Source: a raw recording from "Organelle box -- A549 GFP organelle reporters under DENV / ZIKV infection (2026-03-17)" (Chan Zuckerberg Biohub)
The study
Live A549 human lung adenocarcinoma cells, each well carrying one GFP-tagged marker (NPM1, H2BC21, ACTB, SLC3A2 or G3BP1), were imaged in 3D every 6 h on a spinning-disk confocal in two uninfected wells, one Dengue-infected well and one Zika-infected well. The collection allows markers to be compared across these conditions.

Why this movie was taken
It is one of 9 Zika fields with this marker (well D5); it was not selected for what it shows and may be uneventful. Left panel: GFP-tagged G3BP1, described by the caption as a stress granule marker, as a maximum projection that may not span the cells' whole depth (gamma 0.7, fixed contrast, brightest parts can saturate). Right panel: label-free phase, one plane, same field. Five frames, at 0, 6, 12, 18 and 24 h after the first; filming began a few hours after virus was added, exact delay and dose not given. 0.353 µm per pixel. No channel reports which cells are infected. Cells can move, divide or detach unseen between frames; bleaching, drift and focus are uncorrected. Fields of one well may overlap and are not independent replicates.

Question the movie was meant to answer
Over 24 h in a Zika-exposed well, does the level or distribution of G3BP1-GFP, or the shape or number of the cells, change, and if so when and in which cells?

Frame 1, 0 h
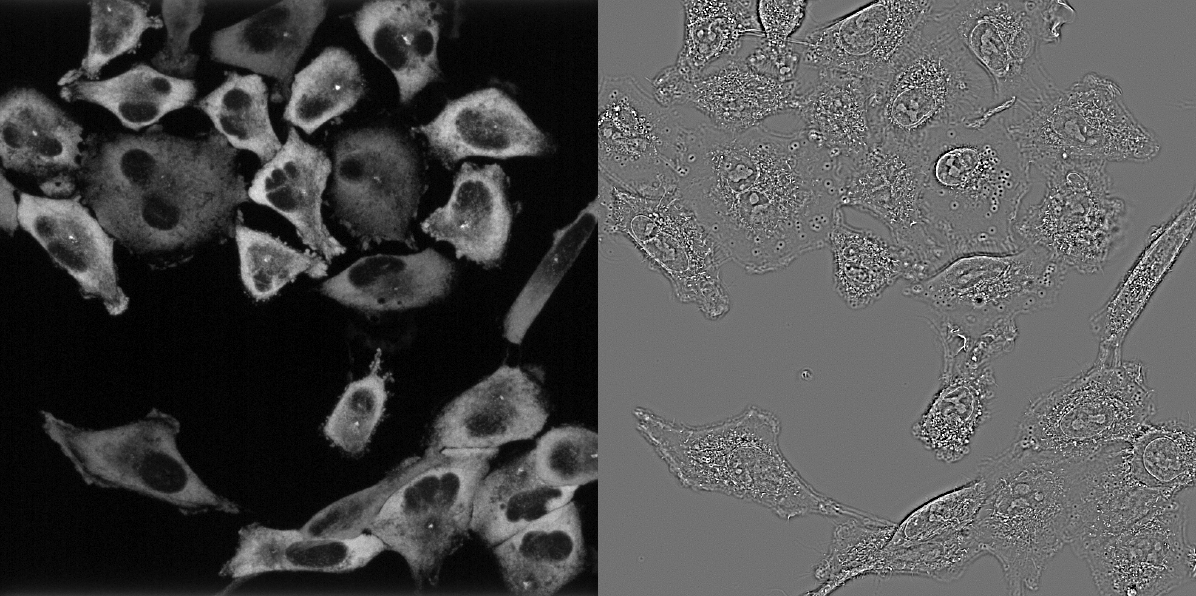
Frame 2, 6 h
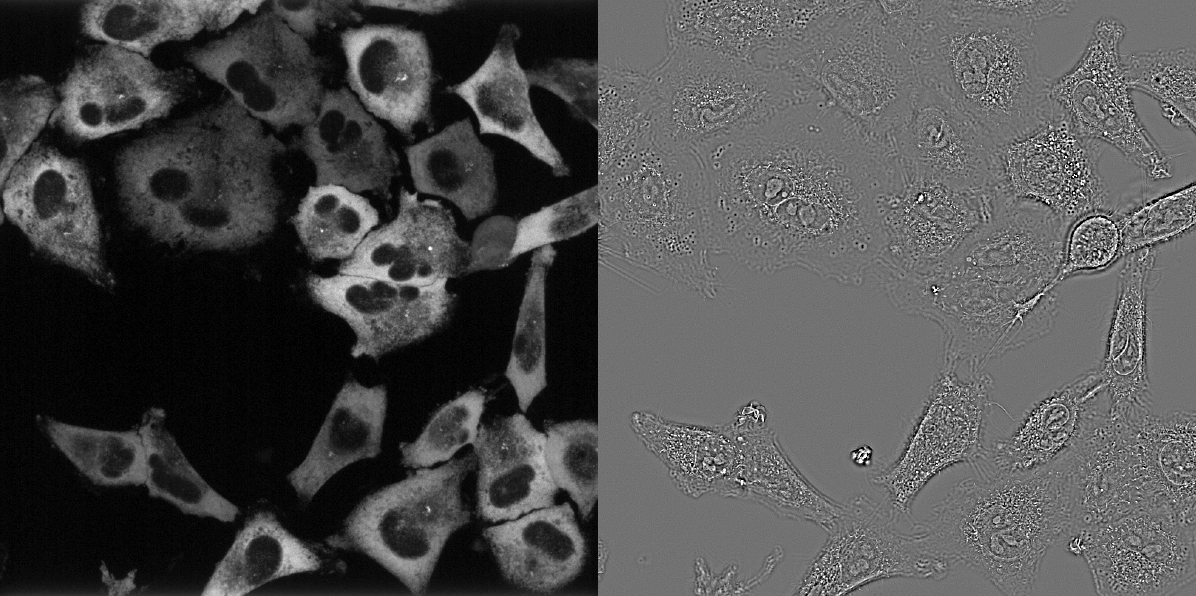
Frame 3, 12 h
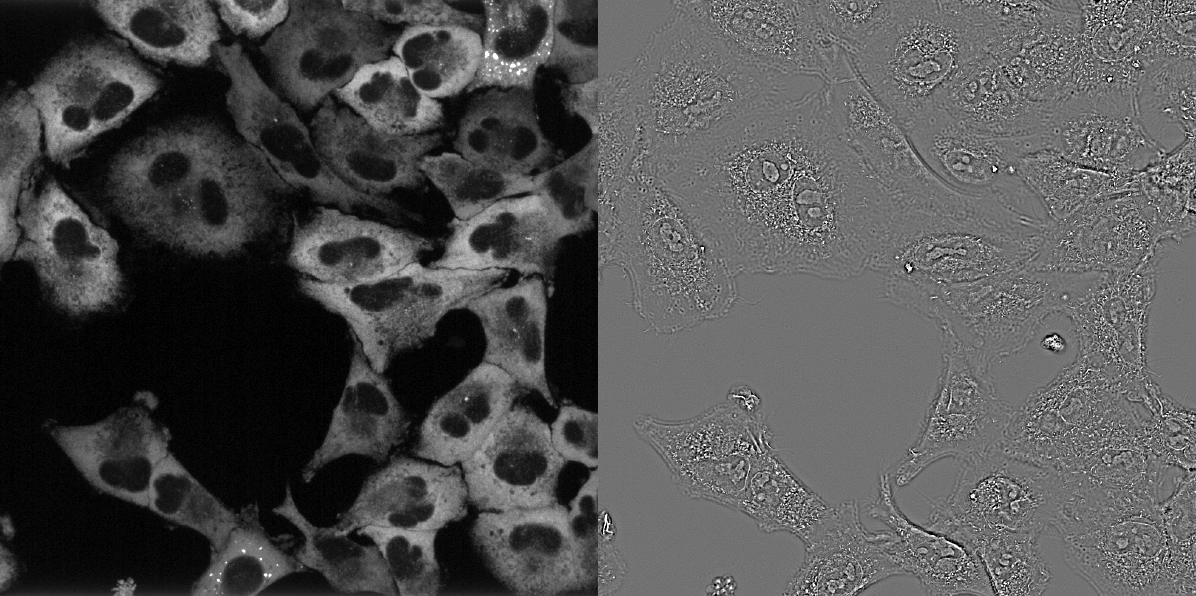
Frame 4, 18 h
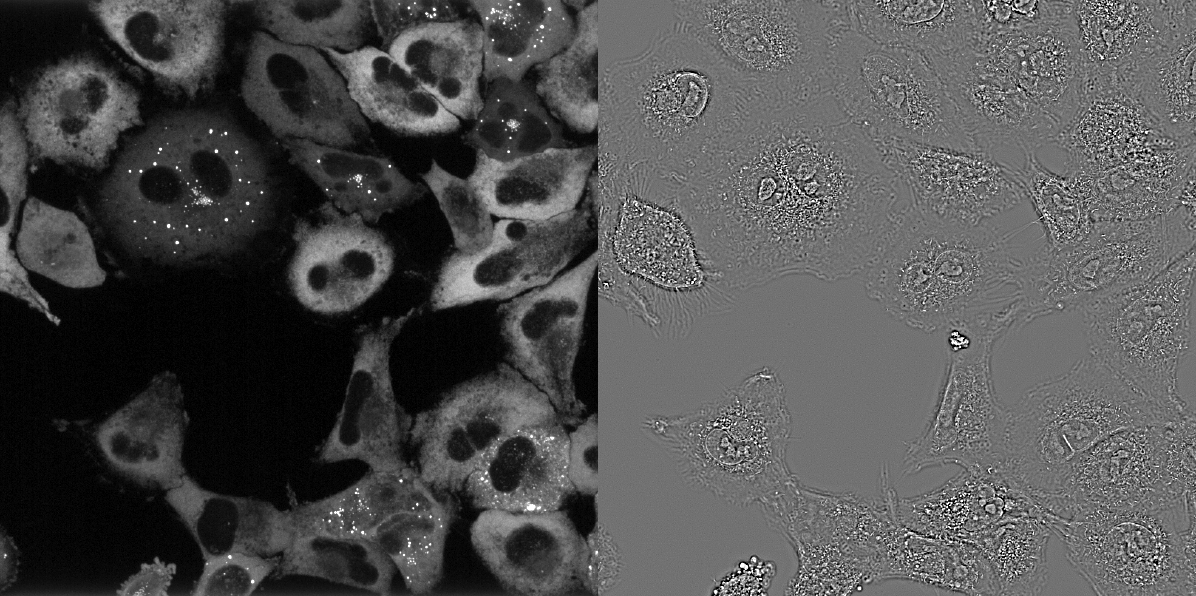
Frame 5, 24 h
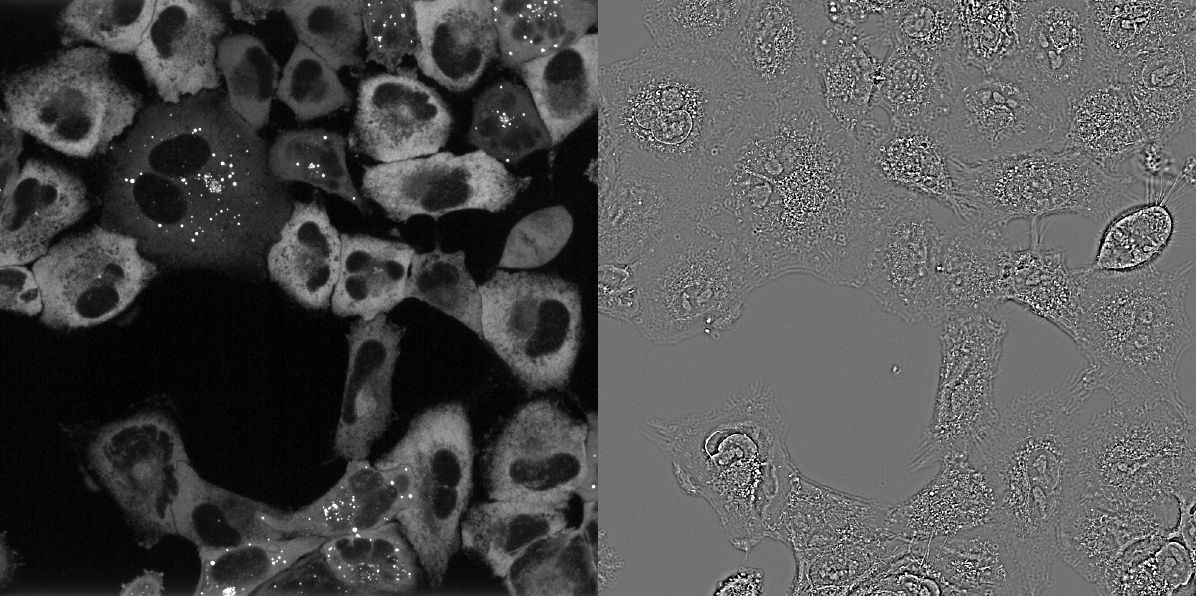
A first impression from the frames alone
One giant cell condenses G3BP1 across its whole cytoplasm within 6 h, first as a ring of puncta around both nuclei, then as a one-sided cluster. This cell is traceable throughout. It is almost granule-free at 12 h. At 18 h it has about thirty round puncta, many roughly encircling the nuclei at mid-cytoplasm and leaving the thin margin nearly free, plus a tight cluster between the nuclei. By 24 h most puncta lie on one side and the nuclei have shifted the other way. The ring could mark the edge of the thick, ER-rich endoplasm where mRNA is plentiful, and the later asymmetry could reflect microtubule transport toward a centrosome or recentring of a growing perinuclear compartment. Both are guesses. Notes report a nearly constant total signal, which supports redistribution over synthesis.

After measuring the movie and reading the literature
Giant cell's granules: one knot plus a halo
In a Zika-exposed well, one giant two-nucleus cell went from almost no G3BP1 granules to about sixty within six hours, as a tight knot beside the nuclei plus a loose halo, and its later lopsided look can be accounted for by where the nuclei sit, without granules moving to one side.

First, what could not be tested: nothing marks infection, ER, centrosome or microtubules; there are no z-stacks and nothing between 12 and 18 h. All measurements of layout are from one cell.

This large, flat, binucleate A549 cell can be followed through all five frames. Its G3BP1-GFP is diffuse for 12 h apart from faint specks. Peaks then rise from 5 to 61 at 18 h and 68 at 24 h. Total GFP is nearly flat while the granule-scale excess about doubles, so a minority of existing G3BP1 condensed.

The proposed sequence, ring then cluster, does not hold. A tight knot beside the nuclei and scattered granules are both present at 18 h and at 24 h. The scattered granules avoid the margin and lie nearer the nuclei than chance, even with GFP weighting, but at 18 h they are not significantly narrower than the GFP-weighted null, so 'halo' is the better word. They are about twice as frequent in the phase-granular zone as by area. That fits the organelle-rich endoplasm, but may only restate nearness to the nuclei.

The one-sidedness at 24 h is explained by nuclear position: randomly placed granules would look as one-sided (p=0.84). Directed transport is not needed, though not excluded. Nor is a growing compartment supported: the granular zone kept its area after 12 h, and the nuclei had been 8.1 um off-centre at 6 h, before any granules, against 9.4 um at 24 h.

Granules rise in 2 of 2 other Zika fields, less in 1 of 1 dengue, and not in 2 of 2 uninfected fields. In ZIKV_4 at 18 h about 12 of about 17 granular cells show a knot plus scatter, by eye, including a second binucleate giant, smooth at 12 h. In ZIKV_7 many cells look merely scattered.

Could the processing make this? Maximum projection can put granules at different depths side by side, so the knot may be looser in 3D and the halo partly thickness; granules over nuclei were excluded; gamma, downsizing and saturation blur size and brightness. None would create sixty puncta in one cell while neighbours in the same frame stay smooth.

The record reports nothing on this and has no paper. The nearest work opened, PMC10830107, already shows G3BP1 granules in Zika-infected A549 RNase L-knockout cells; PMC11236161 reports none in A549. What is left is the layout in a followed living cell. Cause and mechanism are untested.

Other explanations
R1 Microtubule transport makes the granules one-sided (about 10%). For: drug-induced stress granules coalesce near the nucleus along microtubules (PMC3216988). Against: the knot exists at 18 h and the dispersed granules have no excess one-sidedness at 24 h. Transport in the unseen 12-18 h is not excluded; no drug or minute-scale data.
R2 The halo simply follows cell thickness (about 30% as a full account of the halo; compatible with the best explanation). For: the GFP-weighted null removes part of the nearness and all significance of the ring's narrowness (p=0.14). Against: nearness survives that null. Projected GFP is a poor thickness proxy; z-stacks needed.
R3 Granules stay fixed to the substrate while the nuclei move (about 15%). Against, weakly: identity registration leaves 9.0 px median distance, best rotation about the nuclei 6.9 px (median over angles 10.4), but minima are shallow. Not excluded. It shares with the best explanation the point that the nuclei, not granules, cause the asymmetry.
R4 Generic stress, phototoxicity or a well effect rather than virus (about 15%). Against: 2 of 2 uninfected fields in two wells, imaged alike, stay nearly granule-free. For: only one Zika well and no infection marker.
R5 Focus, bleaching, saturation or drift artefact (<3%): total GFP flat, neighbours smooth in the same frames.
R6 RNase L bodies against true stress granules: undecided within the best explanation (PMC7008361).

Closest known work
Nearest: PMC10830107 (passages opened): ZIKV and WNV RNAs are prone to G3BP1-dependent condensation, and G3BP1 stress granules are imaged in RNase L-knockout A549 24 h after ZIKV. Same: virus, line, marker, rough time. Differs: fixed, knockout cells; no layout followed over time in the passages read. Left as new: only the knot-plus-halo layout in a followed living cell and the geometric account of its asymmetry.
PMC7008361 (opened): A549 cells form small spherical G3BP1 RNase L bodies after poly(I:C), with live imaging. Differs: no Zika or juxtanuclear knot in the passages read.
PMC6613768 (opened): ZIKV restricts stress granules; 1-25% of untreated infected cells have them, by marker. Differs: Huh7, fixed.
PMC11236161 (opened): states that ZIKV did not induce stress granules in A549 (24 h, MOI 0.1). Conflicts with this well; dose unknown here.
PMC8699624 (opened): ZIKV gathers ER into one viroplasm beside a concave nucleus by 24 h in SNB19, near centrosome and Golgi MTOC. Differs: no G3BP1 in the passages read.
PMC10754076 (opened): live ZIKV replication compartments converge near the nucleus independently of microtubules. Differs: ER marker.
PMC3216988 (opened): drug-induced stress granules coalesce perinuclearly, microtubule-dependently. Differs: no virus.

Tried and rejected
1. Peak threshold 0.06 picked up texture (21-30 false peaks before onset); 0.10 and above used instead.
2. At 0.15 whole-field counts, the main movie shows no rise (340, 188, 214, 347, 316) because bright cells' texture dominates; only 0.25 separates (73, 29, 55, 213, 182). Counts are per field, not per cell, while cell cover rises.
3. A check outlines clipped neighbours and made a false third nucleus at 12 h; redrawn in a check, but the GFP totals were not redone.
4. Nuclei of this cell seem to enlarge (summed 246, 311, 459 um2 at 12, 18, 24 h). The population test failed: segmentation missed nuclei, one of this cell's included. No claim.
5. Matching granules from 18 to 24 h: minima too shallow.
6. Knot size by automatic clustering is unstable (13 then 8 peaks; 19 then 21 in a fixed circle).
7. Cluster granules dimmer than outer ones: 0.35 against 0.58 at 18 h, but 0.43 against 0.46 at 24 h. Not claimed.
8. At 24 h the radial spread is narrower than both nulls (5.4 against 8.0 and 7.5 um, p<=0.0013), at 18 h only against area: a halo, not a consistent ring.
9. Seeding by earlier specks, and nuclear displacement as specific to the granular phase: not supported.

